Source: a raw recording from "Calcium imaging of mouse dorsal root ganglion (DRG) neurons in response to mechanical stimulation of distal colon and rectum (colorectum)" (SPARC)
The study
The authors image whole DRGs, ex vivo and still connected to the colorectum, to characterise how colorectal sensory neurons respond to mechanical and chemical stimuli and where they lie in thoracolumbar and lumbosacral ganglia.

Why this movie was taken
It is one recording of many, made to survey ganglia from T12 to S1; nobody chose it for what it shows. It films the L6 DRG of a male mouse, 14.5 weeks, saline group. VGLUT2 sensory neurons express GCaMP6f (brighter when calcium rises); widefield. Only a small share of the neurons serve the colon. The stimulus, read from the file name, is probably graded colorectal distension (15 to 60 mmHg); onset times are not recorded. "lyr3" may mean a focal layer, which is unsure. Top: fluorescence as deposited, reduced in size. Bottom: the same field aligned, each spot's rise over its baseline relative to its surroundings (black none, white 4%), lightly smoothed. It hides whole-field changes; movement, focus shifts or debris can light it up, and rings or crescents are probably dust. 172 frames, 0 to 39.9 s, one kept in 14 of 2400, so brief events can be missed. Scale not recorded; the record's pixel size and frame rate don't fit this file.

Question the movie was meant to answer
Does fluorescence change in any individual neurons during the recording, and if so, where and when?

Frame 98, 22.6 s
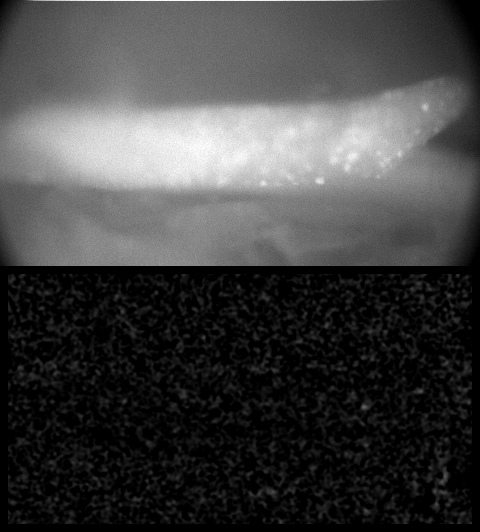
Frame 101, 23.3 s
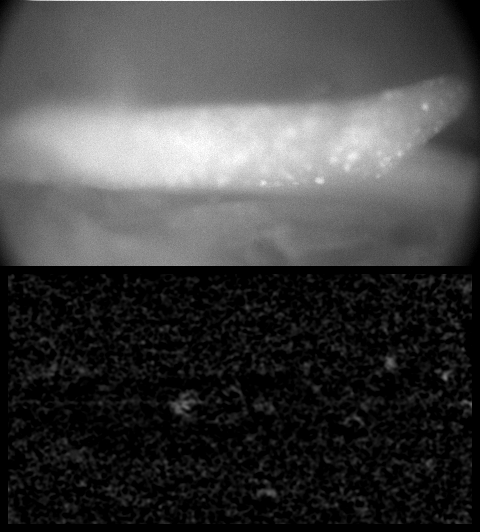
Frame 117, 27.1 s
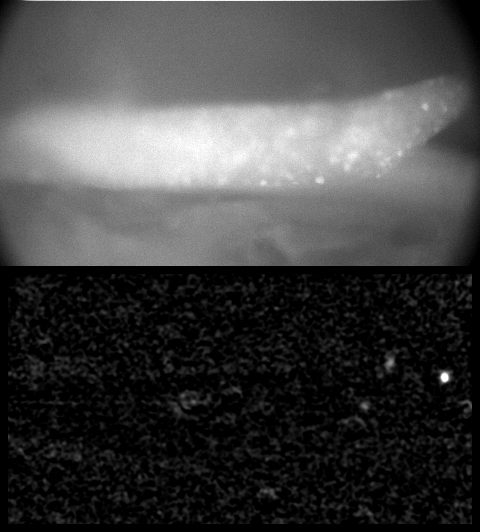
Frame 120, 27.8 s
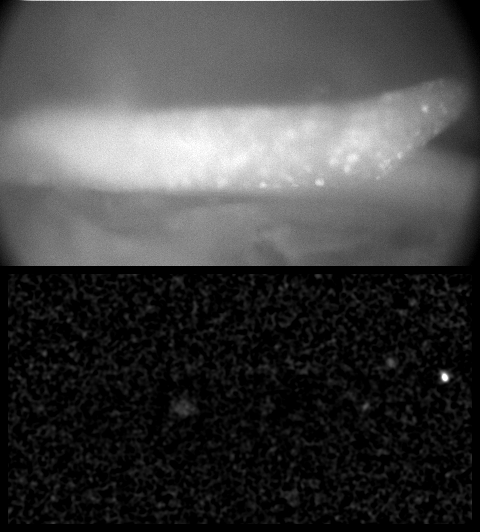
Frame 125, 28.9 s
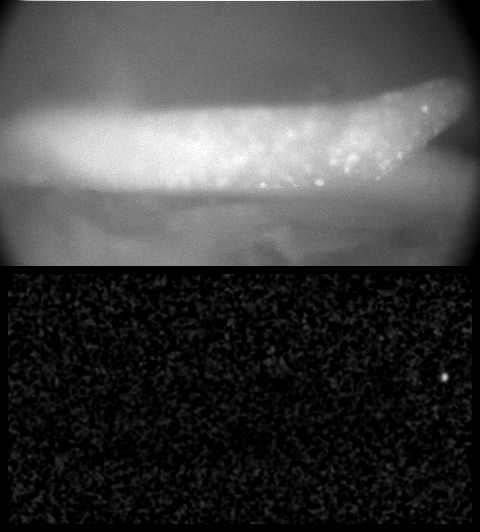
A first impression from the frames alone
A tip neuron, undetected through three displacements, gives by far the largest response during the fourth. Frames and notes: no clear rise here during the first three displacements. It is weak at 23.3 s, about 0.7 s after the fourth and largest shift, reaches about 11% by 24.0 s and 13% near 25.2 s, and is visible in the raw fluorescence. It recovers by about 31.7 s, while the other responders are lost by 28.9 s. Inference: this near all-or-none recruitment would suit a high-threshold visceral afferent, but sensitisation by the earlier loads or traction on its axon could do the same. The notes say a companion recording shows it firing at the second step, so its threshold may move.

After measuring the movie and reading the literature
Gut-sensing neuron answers only the last stretch step
One nerve cell at the end of a mouse sensory ganglion stayed silent through three presumed stretches of the bowel and lit up strongly in the fourth, but in another run probably the same cell also answered the second and third, so its threshold is not settled.

What cannot be tested comes first: pressure was not logged, no run was repeated at one focal plane, and the nerve was not pulled without distension. Threshold and cause are therefore inferred.

Near the end of this L6 ganglion one soma does nothing detectable in three bowel-distension steps, then gives the strongest calcium response of the movie in the fourth. The pixels confirm this for that one cell. Step changes were -0.2, 0.5, -0.1 and 12.1 %, and only the last exceeds random tissue sites. In absolute light it is over twice the next responder. The rise starts about 0.7 s after the tissue moves, is visible in raw frames, and decays with a 1.7-s time constant after the tissue has returned. A bright neighbour shows no rise. Movement, focus, averaging or frame-dropping would not do this.

The ordinary reading is a high-threshold muscular afferent. The source laboratory defines these as answering 30-60 but not 15 mmHg and found 18 % of L6 colorectal afferents in that class. At this focal plane the cell ignores mucosal shear. Answering only the top step is narrower than the definition.

A second distension run, lyr2_1, complicates it. At the same place, responses appear at steps 2, 3 and 4. Blurring this soma's image with no shift predicts steps 2 and 4 well (r 0.91-0.92), step 3 less well (0.67-0.69). The step-2 response is nearly full size with almost no ganglion movement, and step 3 is weaker than step 2. These facts argue against ganglion traction and progressive sensitisation. A small step-1 signal there is above noise but almost three pixels off-centre; it is probably a neighbour, yet a low-threshold cell is not wholly excluded.

So the recruiting step differs in 1 of 1 soma across 2 readable runs. Is that a changed threshold? The evidence is even at best. Of three other responders of this movie, one keeps its step pattern across the runs, one keeps three of four steps, and one loses its step-1 response. In lyr2_1 step 3 is also weaker than step 2 in three other listed cells, so the stimulus itself may have varied, or cells adapted. Two cells stacked in depth remain possible. Whole-nerve distension responses are repeatable elsewhere.

The nearest paper, PMC6513768, already describes the class by the same method. What is left as new is one cell's inconsistent step pattern. Verdict: observation confirmed, high-threshold reading partly supported, novelty small. Full-rate stacks with the valve log and repeats at one plane would settle it.

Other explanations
1. Pressure delivery or gut tone differed between runs or steps (about 35 % as the cause of the between-run change). For: no log; step 3 is weak in 4 listed cells of lyr2_1; the small tip cell answers step 1 only here; c389 answers step 3 only in lyr2_1 (0.3 vs 1.7 %). Against: c364 keeps its pattern (2.5/2.1 vs 2.7/2.7 % at steps 2/3). It does not undo the step-4 response.

2. Two axially stacked cells, so lyr2_1 shows a different neuron (about 15 %). For: another focal plane, wider footprint, a probable neighbour 2-3 px away. Against: zero-shift blur match at steps 2 and 4.

3. Sensitisation by the three earlier loads. Possible in lyr3_1 alone. Against: lyr2_1 responds strongly after one load and less at step 3. About 7 %.

4. Traction on axon or ganglion. The shift is largest at step 4 in both runs. Against: near full-size response at lyr2_1 step 2 with almost no ganglion shift. About 4 %; traction nearer the gut untested.

5. Fatigue from earlier protocols, if lyr3 was filmed last. Untestable: no recording times.

6. Low-threshold afferent that failed in this run. Not excluded, given the ambiguous lyr2_1 step-1 signal; about 15 %.

7. Motion, focus or dust. Against: compact soma, lag, slow decay with tissue back, flat neighbour. Under 2 %.

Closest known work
Nearest: PMC6513768 (opened). 791 colorectal afferents imaged the same way; 18.2 % of L6 cells are HT-muscular and cluster caudally. Same: a distension-responsive L6 cell towards one pole (which pole is unknown here). Differs: in the passages read, no run-to-run test of single cells; it describes the stimuli as reproducible.

PMC7991386 (opened): same preparation, stimulus and class; population proportions only.

PMC10894664 (opened): repeated ramp distensions give repeatable whole-nerve discharge; splanchnic nerve, not single cells.

PMC5117853 (opened): skin-evoked DRG GCaMP3 responses stable over 90 min, no new responders in controls; skin, not gut.

PMC13254814 (opened): bladder type III afferents, near-silent until noxious pressure; similar recruitment, other organ.

PMC3791392 (opened): afferent endings in mouse colon; no match in the passages read.

PMC3025511, PMC2838514 and PMC7141966 were not in the open collection.

Left as new: only one cell's differing step pattern between two runs, which is not yet a demonstrated threshold change.

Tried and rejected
- Motion or focus as the source: rejected by the control cell, random-site nulls, onset lag and decay.
- A hidden rise in steps 1-3: none beyond the nulls.
- "This cell fires at all four steps in lyr2_1": not accepted; step 1 exceeds the null but is 2.8 px off-centre. A weak own contribution remains possible.
- "Also responds to shear (lyr1_3)": not accepted; broad blob (half-area 107 vs 26 px) at (445.9,110.0).
- lyr2_1 and lyr3_1 as simultaneous views from two cameras: rejected; step onsets differ (21.2 vs 22.6 s).
- "Co-responders keep their step pattern": my earlier wording was too strong; a systematic pass supports it fully for 1 of 3. Cells seen only in lyr2_1 cannot be compared because focus differs.
- c364 as a stable reference: weakened; in lyr1_2 the signal at its position is at steps 3-4, not 2-3, though another layer may show another cell.
- Recording order from baseline brightness: not attempted.

